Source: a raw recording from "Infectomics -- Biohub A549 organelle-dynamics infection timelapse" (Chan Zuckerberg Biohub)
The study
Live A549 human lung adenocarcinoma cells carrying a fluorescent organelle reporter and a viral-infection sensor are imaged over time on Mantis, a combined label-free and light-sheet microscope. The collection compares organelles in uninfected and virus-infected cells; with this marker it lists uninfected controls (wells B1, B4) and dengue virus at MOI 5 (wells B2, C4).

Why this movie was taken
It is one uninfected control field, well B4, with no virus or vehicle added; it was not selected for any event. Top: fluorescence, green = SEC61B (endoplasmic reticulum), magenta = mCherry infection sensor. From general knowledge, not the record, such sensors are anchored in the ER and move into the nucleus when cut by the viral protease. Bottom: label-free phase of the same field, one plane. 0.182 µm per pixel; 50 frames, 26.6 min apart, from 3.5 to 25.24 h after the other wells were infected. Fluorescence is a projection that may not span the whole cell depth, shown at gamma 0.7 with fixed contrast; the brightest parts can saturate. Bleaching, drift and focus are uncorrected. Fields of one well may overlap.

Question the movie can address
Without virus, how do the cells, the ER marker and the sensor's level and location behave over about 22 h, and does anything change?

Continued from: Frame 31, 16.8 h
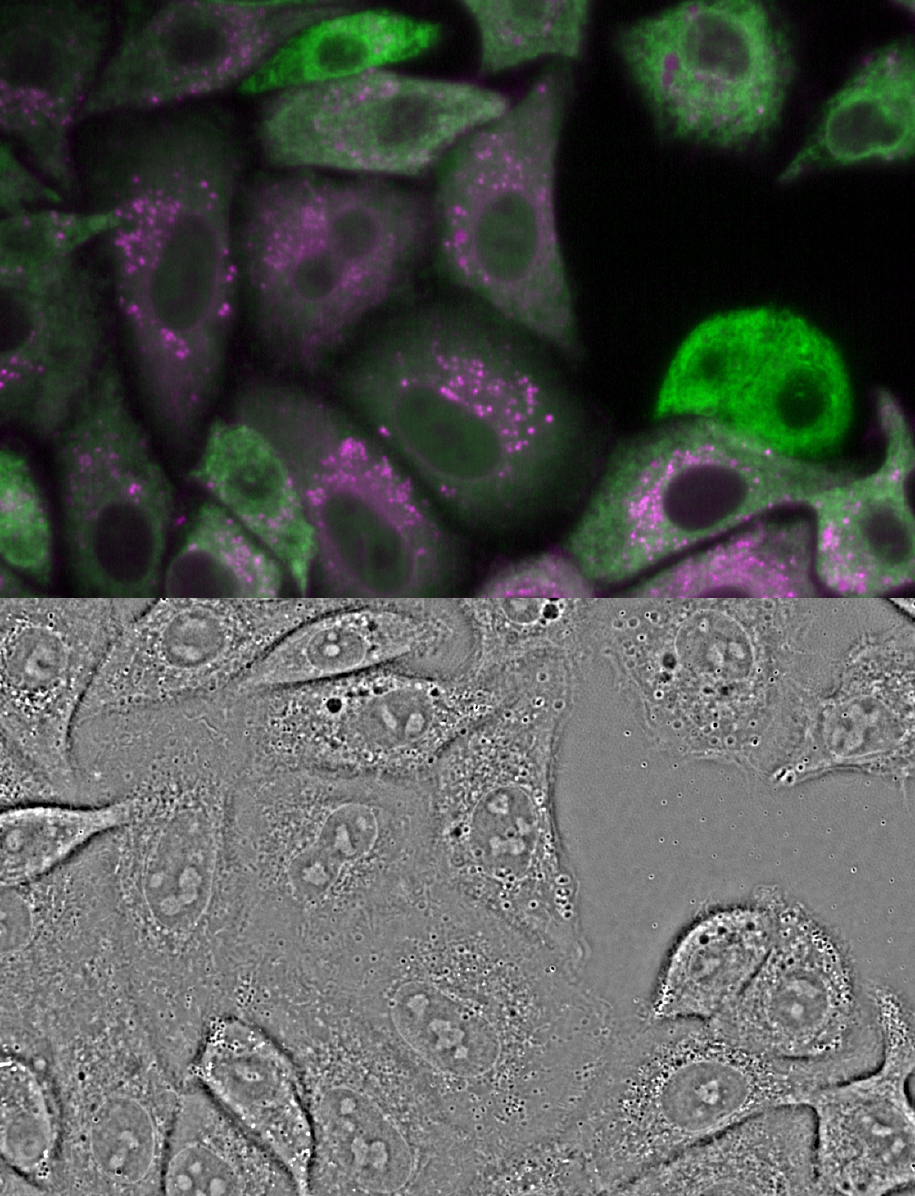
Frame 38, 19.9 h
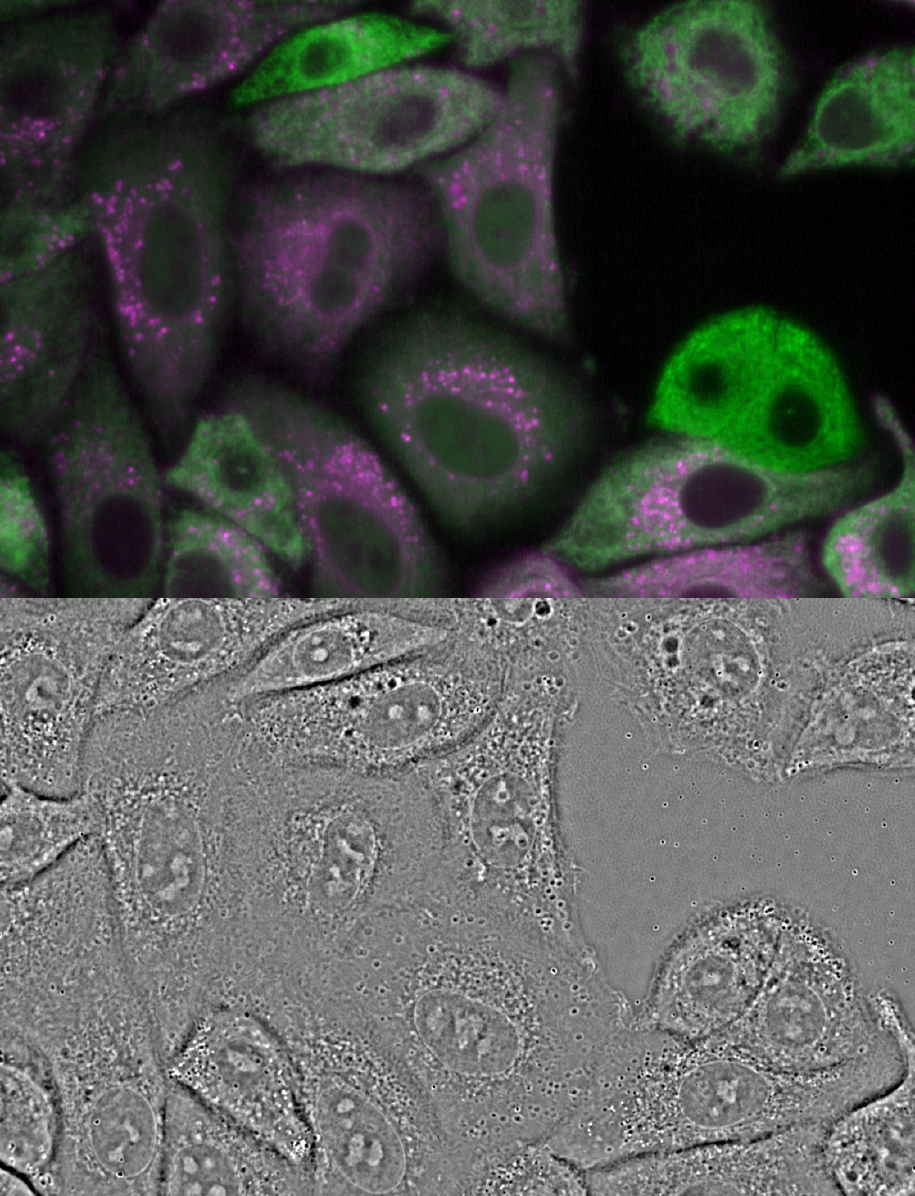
Both halves of the compact pair have now spread. The left half kept its thick, sharp phase edge at 16.8 h, then flattens between about 17.7 and 19.0 h behind a ruffled margin, following its partner by a few hours. The phase seam persists, so they still read as two cells, each probably shifting from cortical contraction to adhesion and actin protrusion.

Below them, the lower right cell loses its broad contact with its neighbour by 18.6 h and becomes compact, keeping a slender process, while the neighbour extends a tapering lamella beneath the pair. The spindle cell over the sheet broadens again, nucleus intact.

In the two-lobed cell the lobes draw closer together, with hazy mCherry still on the indented side, so nuclear shape is also changing. Sensor puncta in the large sheet cell gather into an arc around its nucleus.

In the upper right cell the sensor spots are dimmer, but they still sit on the dark phase bodies, where SEC61B is reduced, so the link between mCherry and those compartments holds. No nucleus fills with mCherry.

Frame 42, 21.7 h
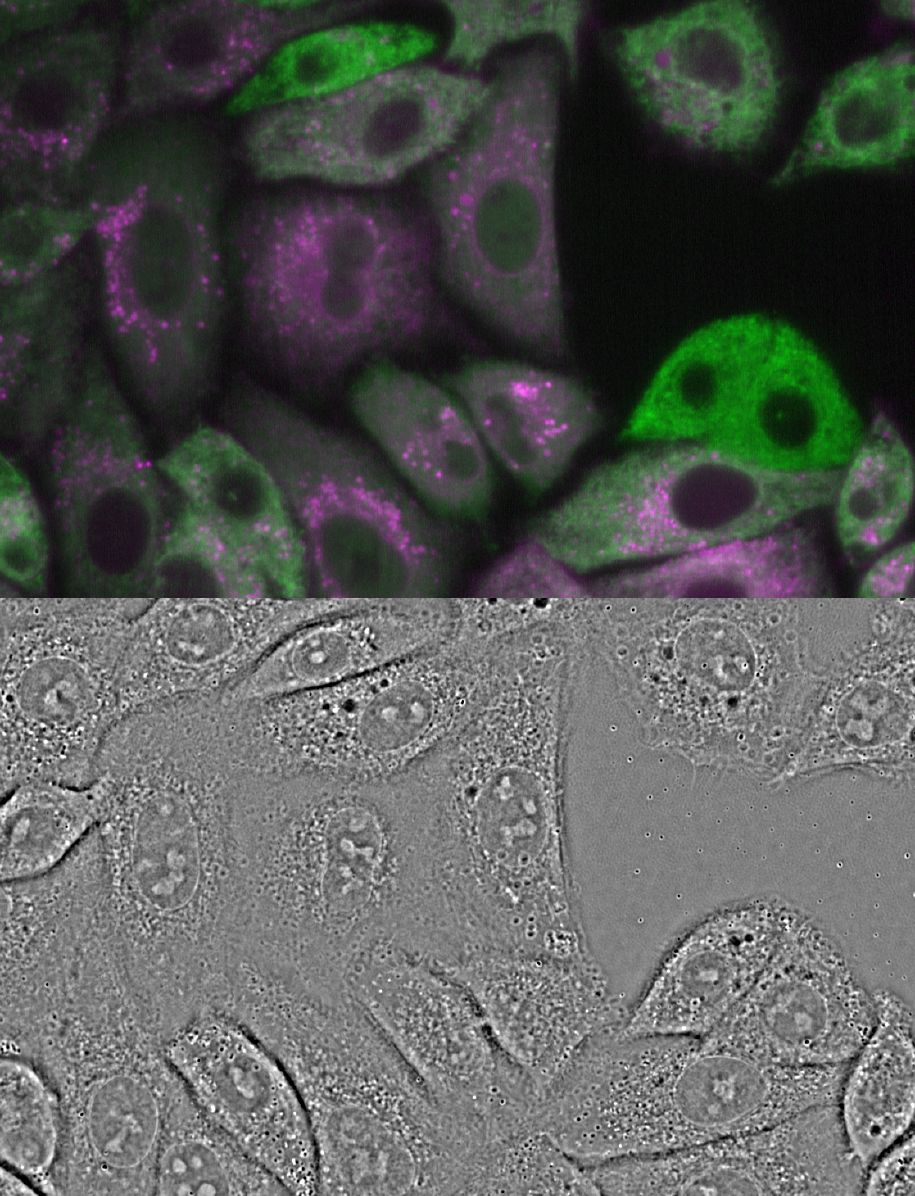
Two control cells divide within this interval. The large sheet cell still has a nucleus and nucleoli at 20.4 h, but both have disappeared from phase by 20.8 h as its margins pull in, marking mitotic entry and probable nuclear envelope breakdown. At 21.2 h it is fully rounded, with sensor puncta ringing an elongated, puncta-free centre that is probably the chromosome and spindle region. By 21.7 h a cleft separates two respreading daughters, each inheriting puncta, so the sequence takes roughly an hour.

The lower right cell keeps its process until 20.4 h and rounds up by 20.8 h. By 21.2 h two small rounded cells lie side by side in its place, so cleavage has probably already happened, and by 21.7 h the daughter within the field is respreading with a dark nucleus, its sister partly outside. Its earlier compaction may have been the approach to mitosis.

Even with the nuclear barrier lost and rebuilt, no nucleus fills with mCherry, as expected for uncut sensor.

In the upper right cell, the sensor spot beside the nucleus stays over its dark phase body, further supporting storage inside that compartment.

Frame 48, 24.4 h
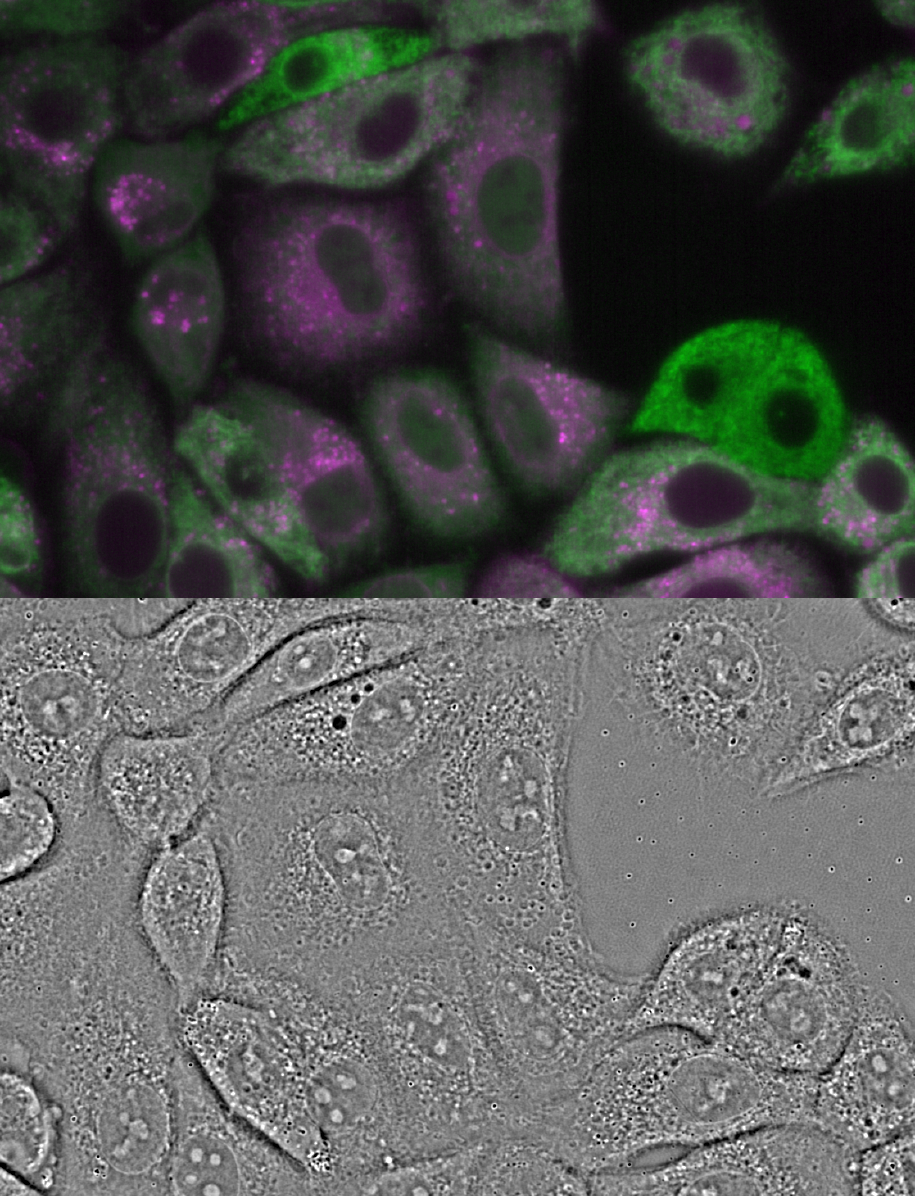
Two more control cells divide, so proliferation continues without virus. The spread cell at the lower edge, with an arc of sensor puncta around its nucleus at 21.7 h, is round by 22.1 h. Its puncta flank a clear central band, probably the chromosomes and spindle. By 22.6 h it has split, with one daughter mostly outside the field. The visible daughter's puncta are clumped, then sit beside a re-formed nucleus by 23.0 to 23.5 h.

The left sheet cell narrows at 23.5 h with its puncta packed along one flank, rounds by 23.9 h, and by 24.4 h forms two daughters joined by a thin neck, probably the late cytokinetic bridge. Both inherit puncta, so vesicles are shared out without needing re-synthesis.

Daughters of the earlier sheet-cell division have flattened, with nucleoli visible again. The spindle cell beside them lengthens, then shortens while overlapping the new daughter. No nucleus, including the re-formed ones, fills with mCherry.

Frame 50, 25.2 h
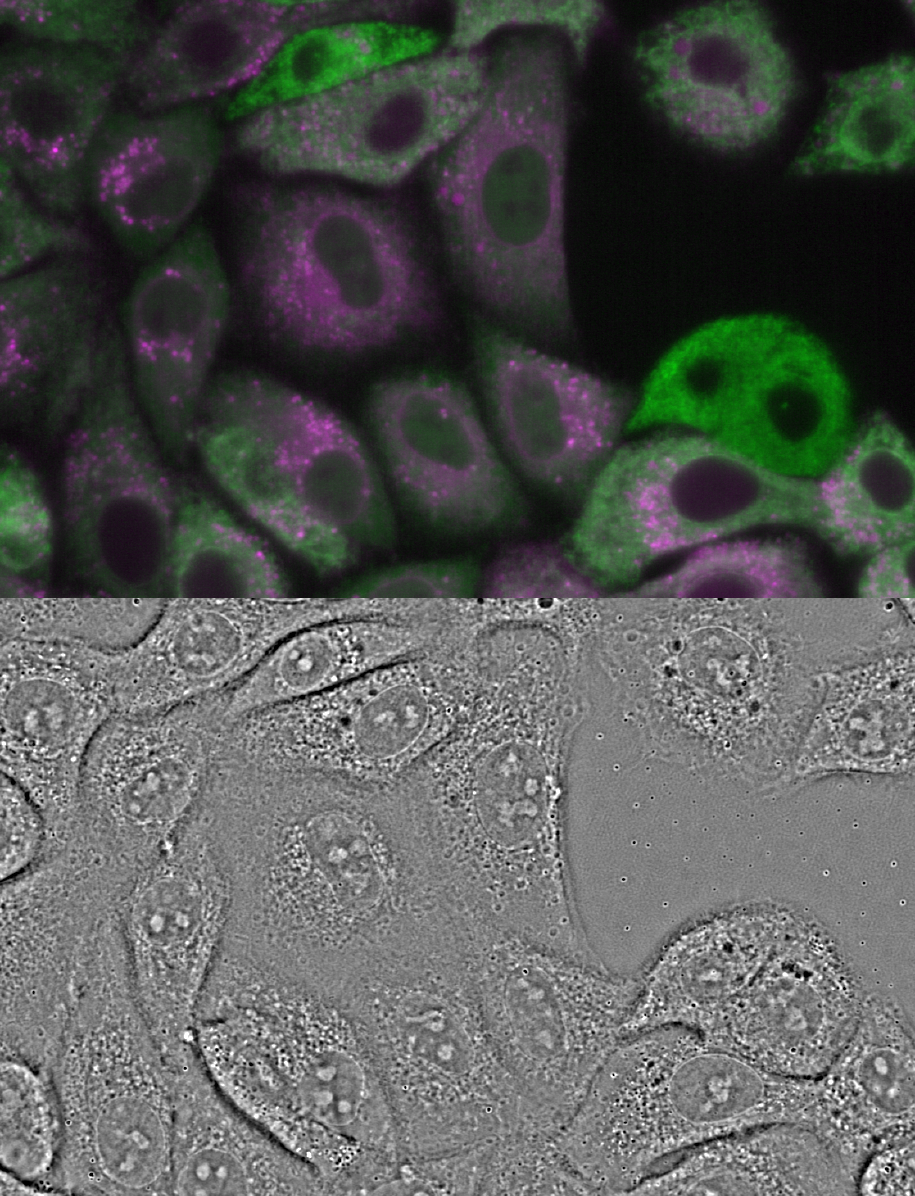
The two newest daughters, from the left sheet cell, exit mitosis and rebuild interphase organization. At 24.4 h they are compact with no clear nucleus in phase. By 24.8 h they are flattening as nuclei and nucleoli reappear, and by 25.2 h nucleoli are distinct, consistent with resumed ribosomal RNA synthesis. They draw apart, leaving a small refractile dot near their former neck, possibly a midbody remnant.

Their sensor puncta move from loose clusters to an arc beside the upper nucleus and mostly one side of the lower, probably as interphase microtubules reposition the vesicles. Both nuclei exclude the puncta, and their weak mCherry haze is no stronger than in their mother's nucleus at 3.5 h.

The right-edge cell shortens its tapered tail. The compact pair stays joined, its SEC61B seam faint again while the phase seam persists.

Across the 22 h, these uninfected cells migrate, divide and redistribute puncta, and SEC61B loses over 40% of its mean signal, yet no nucleus fills with mCherry. That makes nuclear filling a useful contrast for infected wells, while puncta clustering or a dimmer ER marker alone would not indicate infection.

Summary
Uninfected A549 cells keep their ER continuous with the nuclear envelope, marked by SEC61B, while they migrate, sort membrane and divide. Their mCherry sensor sits mainly in perinuclear puncta, probably endolysosomal, with a weaker diffuse pool and a faint nuclear-envelope rim, present from the start, that fits ER-anchored sensor. From 3.5 to about 20 h, spindle cells repeatedly contract and extend with intact nuclei, and puncta disperse and regroup, which fits microtubule transport. The compact SEC61B-bright pair flattens from about 15.5 to 19 h, one half after the other.

One lower-edge cell almost certainly divided at 6.6 to 7.9 h. Four clearer or probable divisions followed, all late: the large sheet cell (20.8 to 21.7 h), the lower right cell (20.8 to 21.7 h), the sheet cell under the spindle cell (22.1 to 23.5 h) and the left sheet cell (23.9 to 25.2 h). Where they could be followed, daughters inherited puncta and rebuilt nuclei with nucleoli.

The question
Partly answered. Location is clear: no nucleus fills with mCherry, including those re-formed after division. A faint haze lies over nuclei throughout and does not grow: in the cell below the pair it is the same at 3.5 and 25.2 h, and nuclei stay at roughly a fifth to six-tenths of their cytoplasm in most cells. It only looks stronger late because SEC61B over the nucleus has faded. A second uninfected field of this well also shows no filled nuclei in the frames sampled, whereas in one dengue-infected field nuclei brighten from about 6 to 8 h and later saturate.

The baseline is not constant. Mean SEC61B falls by about 43% over 22 h while mean mCherry changes little. The compact pair loses about 30% by 14.1 h at unchanged area, so ER dilution by spreading is not the cause there. Sensor-free control cells and infected cells lose a similar share or more, so bleaching or another shared imaging effect is the likeliest cause; lower expression is not excluded. Several cells, though not all, also shift from discrete puncta toward diffuse mCherry. Cell shape and number change too. A few fields cannot give a false-positive rate.

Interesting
First, sheet cells lose most of their large refractile granules (47 detected at 3.5 h, 4 at 25.2 h), and the punctate share of mCherry falls to about a third to a half in several of them. A second field of the well shows both trends. Granules and puncta do not coincide, so these are probably separate changes, perhaps use of lipid stores and altered lysosomal turnover. Frames of equal sharpness already show the puncta falling, but phase is one plane, so confidence is moderate. Z-stacks with a lipid-droplet dye and LAMP1 would test it, with fresh medium as a comparison.

Second, the compact pair has the strongest SEC61B but no detectable sensor: its mCherry signal is no higher than in control cells that lack the sensor, so masking by SEC61B is not the explanation. Neither half divides in 22 h. Such cells, perhaps through silencing or never receiving the sensor, could not report infection; any link to non-division is uncertain. mCherry staining, and viral antigen staining in infected wells, would test this.

Third, the two-lobed nucleus is most deeply cleft at about 15.5 to 16.8 h and a more continuous bean by 25.2 h, with mCherry haze in its indentation. Its phase outline looks like one waisted contour, which favours reshaping of a single nucleus around the centrosome over two apposed nuclei. Confidence in the mechanism is low; 3D imaging with lamin, DNA and Golgi markers would decide.

